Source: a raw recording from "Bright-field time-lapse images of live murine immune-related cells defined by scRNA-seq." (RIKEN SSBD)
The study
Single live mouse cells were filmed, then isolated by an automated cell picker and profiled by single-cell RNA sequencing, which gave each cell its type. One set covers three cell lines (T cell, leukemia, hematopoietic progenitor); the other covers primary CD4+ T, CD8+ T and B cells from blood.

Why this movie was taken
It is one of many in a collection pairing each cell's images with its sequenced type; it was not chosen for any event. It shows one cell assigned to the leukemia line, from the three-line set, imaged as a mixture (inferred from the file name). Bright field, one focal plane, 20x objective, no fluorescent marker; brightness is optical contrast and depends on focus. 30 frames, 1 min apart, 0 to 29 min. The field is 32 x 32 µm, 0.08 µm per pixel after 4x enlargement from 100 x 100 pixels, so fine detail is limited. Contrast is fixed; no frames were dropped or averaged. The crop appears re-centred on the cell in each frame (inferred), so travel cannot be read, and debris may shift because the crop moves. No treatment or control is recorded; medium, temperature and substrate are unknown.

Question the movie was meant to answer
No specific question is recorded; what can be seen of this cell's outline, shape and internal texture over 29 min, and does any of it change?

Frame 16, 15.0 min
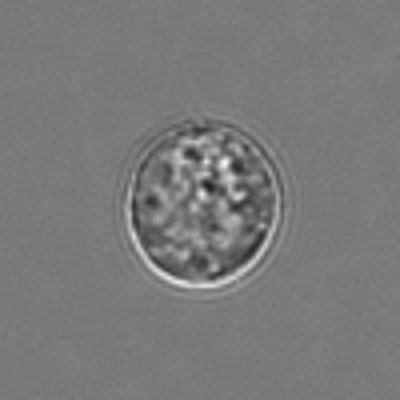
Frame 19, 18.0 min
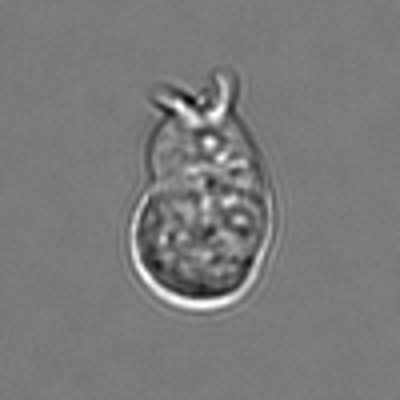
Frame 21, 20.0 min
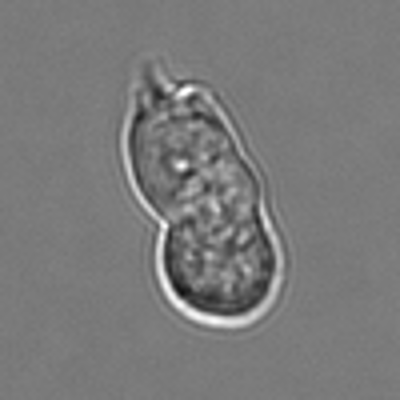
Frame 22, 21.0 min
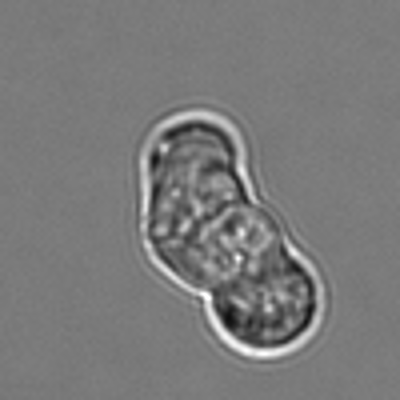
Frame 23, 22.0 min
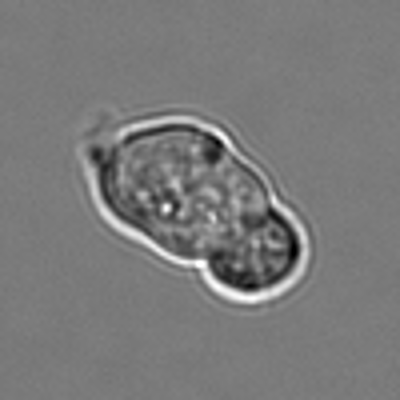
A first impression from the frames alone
Unprompted switch from a quiet round cell to a polarised crawling cell, with a delay between polarity and travel. Frames: the cell is compact and nearly round to 15 min, tapers by 17 min, and is lobed with tip projections at 18 min. Its rear stays almost in place until about 22 min, and the whole body moves off only at 23 min. Polarity therefore precedes travel by about five minutes. No stimulus is recorded. Knowledge: leukocytes and some tumour cells can break symmetry spontaneously. Inference: polarisation and rear release may be separate steps, with adhesion or delayed rear contractility setting the lag. An unseen cue or contact outside the crop is possible.

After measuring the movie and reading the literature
Round leukaemia cell stretches forward, then crawls away
One mouse leukaemia cell that had stayed round and in place for a quarter of an hour pushed out a front, turned it to one side while its back end stayed nearly still, and then crawled away; the other cells filmed did not show the same delay.

What remains after checking is a switch in one cell, without a general delay. Of four leukaemia cells, one goes from a long round rest to crawling. The test that a separate, delayed rear step most needs, a second such start, was not available, and the nearest test came out against it: six restarts after brief pauses in the other three leukaemia cells had front-to-rear lags of 0-2 min. That test is imperfect, as the pauses were short and the selection rule favours fast restarts.

The crop follows the cell, so displayed position says nothing about travel. The faint fixed background pattern, however, gives the crop's own movement with almost no closure error. A speck in the T-cell movie, not used in the fit, becomes steady to about 0.1 um per step after this correction. The main movie has no speck, so the same check could not be made in it. Enlargement and re-centring could not produce the change in shape.

In the recovered frame the cell stays within about 1.2 um of one place until 15 min. It then lengthens, with aspect ratio 1.16 at 16 min and 1.99 at 20 min. Its upper edge is out 6 um by 18 min and nearly 8 by 21, while the rear edges have moved 1.5-2.5 um. At 20-23 min the front swings left and part of the upward advance is withdrawn. The rear lets go at 22-23 min, and the centre ends about 21 um from its start.

How long the rear lags depends on the direction measured: 4-5 min along the first direction, 2-3 along the net track, 1-2 along the final one. Much of the apparent delay may therefore be turning time. Two further points count against the first reader: the cell's centre moves from 16-18 min, not first at 23, and the bottom edge shifted 1.5-1.8 um about when the front appeared.

The simplest account is normal amoeboid start-up. Front first, rear later is described in Dictyostelium under an attractant, with about 14 s between them; spontaneous polarisation is described in human CLL cells. Adhesion, contraction and outside cues are untested; 'unprompted' means only that nothing is seen within 32 um. The record says nothing about motility, and no paper was found. The useful by-product is that travel could be recovered from five of six crops, so the collection could be searched for more starts after long rest.

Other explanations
1. The delay is turning time. The first front is partly withdrawn at 22 min, and along the final direction the rear follows the new front within 1-2 min. Fits the 0-2 min lags at 6 restarts in other cells. About 0.5, now the favoured reading of the delay.
2. Adhesion or late rear contraction holds the rear. The rear edge does hold while the front grows 6-8 um, but no force, marker or perturbation exists. About 0.2.
3. Crop re-centring or stage motion. The crop hides travel, but registration closes over lags of 1-12 frames, and a shift of the field cannot lengthen a cell. The steadiness check was in another movie; if the pattern belongs to the camera, small stage motion in the main movie is not excluded, but would be small beside 16-24 um of edge travel. About 0.05.
4. Unseen cue (neighbour, gradient, flow) outside the crop. No neighbour is visible in frames 14-25; untestable. About 0.25.
5. Late settling, or re-spreading after division or plating. Culture history unknown; no division seen. About 0.2.
6. Blebbing or death. Against: directed travel with stable contrast. About 0.03.
These overlap and do not sum to one.

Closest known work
Nearest: PMC5863766 (opened by keyword passages). Dictyostelium starting toward cAMP protrudes its front first, the rear stays in place and retracts about 14 s later, then the whole cell moves. Same: order of front, held rear, travel. Differs: amoeba, imposed cue, seconds; here 1-5 min depending on axis, with a turn. Left as new: only a single uncued example in a mouse leukaemia line.
PMC7010256 (opened by passages): 10-38% of cultured human CLL cells polarise spontaneously, and polarised cells move faster. Differs: primary human cells; no rear lag in the passages read.
PMC9763939 (opened by passages): B-leukaemia lines are spontaneously motile with uropods under confinement; ROCK inhibition gives elongated adherent cells, likely from failed tail de-adhesion.
PMC4328143 (opened by passages): stochastic, reversible switch to amoeboid motility in zebrafish progenitors.
PMC10110959 (opened by passages): dendritic cells switch between migration modes.
PMC3808352 (abstract only): filamin-A-null neutrophils polarise and extend normally but fail at uropod retraction.

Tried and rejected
Reading travel from the crop: rejected, because the crop follows the cell. Lag-1 registration limited to 20 px failed at some steps of fast movies; a wider multi-lag solution fixed four other movies. plate12_20 was not solved. A first speck track had frames that picked up the cell and was redone. Automatic neck and rear-lobe area was unstable at 18-19 min and not used. The area fall over 0-15 min was not interpreted, because halo depends on focus. The automatic restart rule of a check does not flag the main cell's own slow onset, since it needs 5 um within 5 min of a slow round frame; it is biased toward fast restarts, so the 0-2 min lags may be underestimates. A general 3-5 min lag, stated in an earlier draft, was dropped after a check.

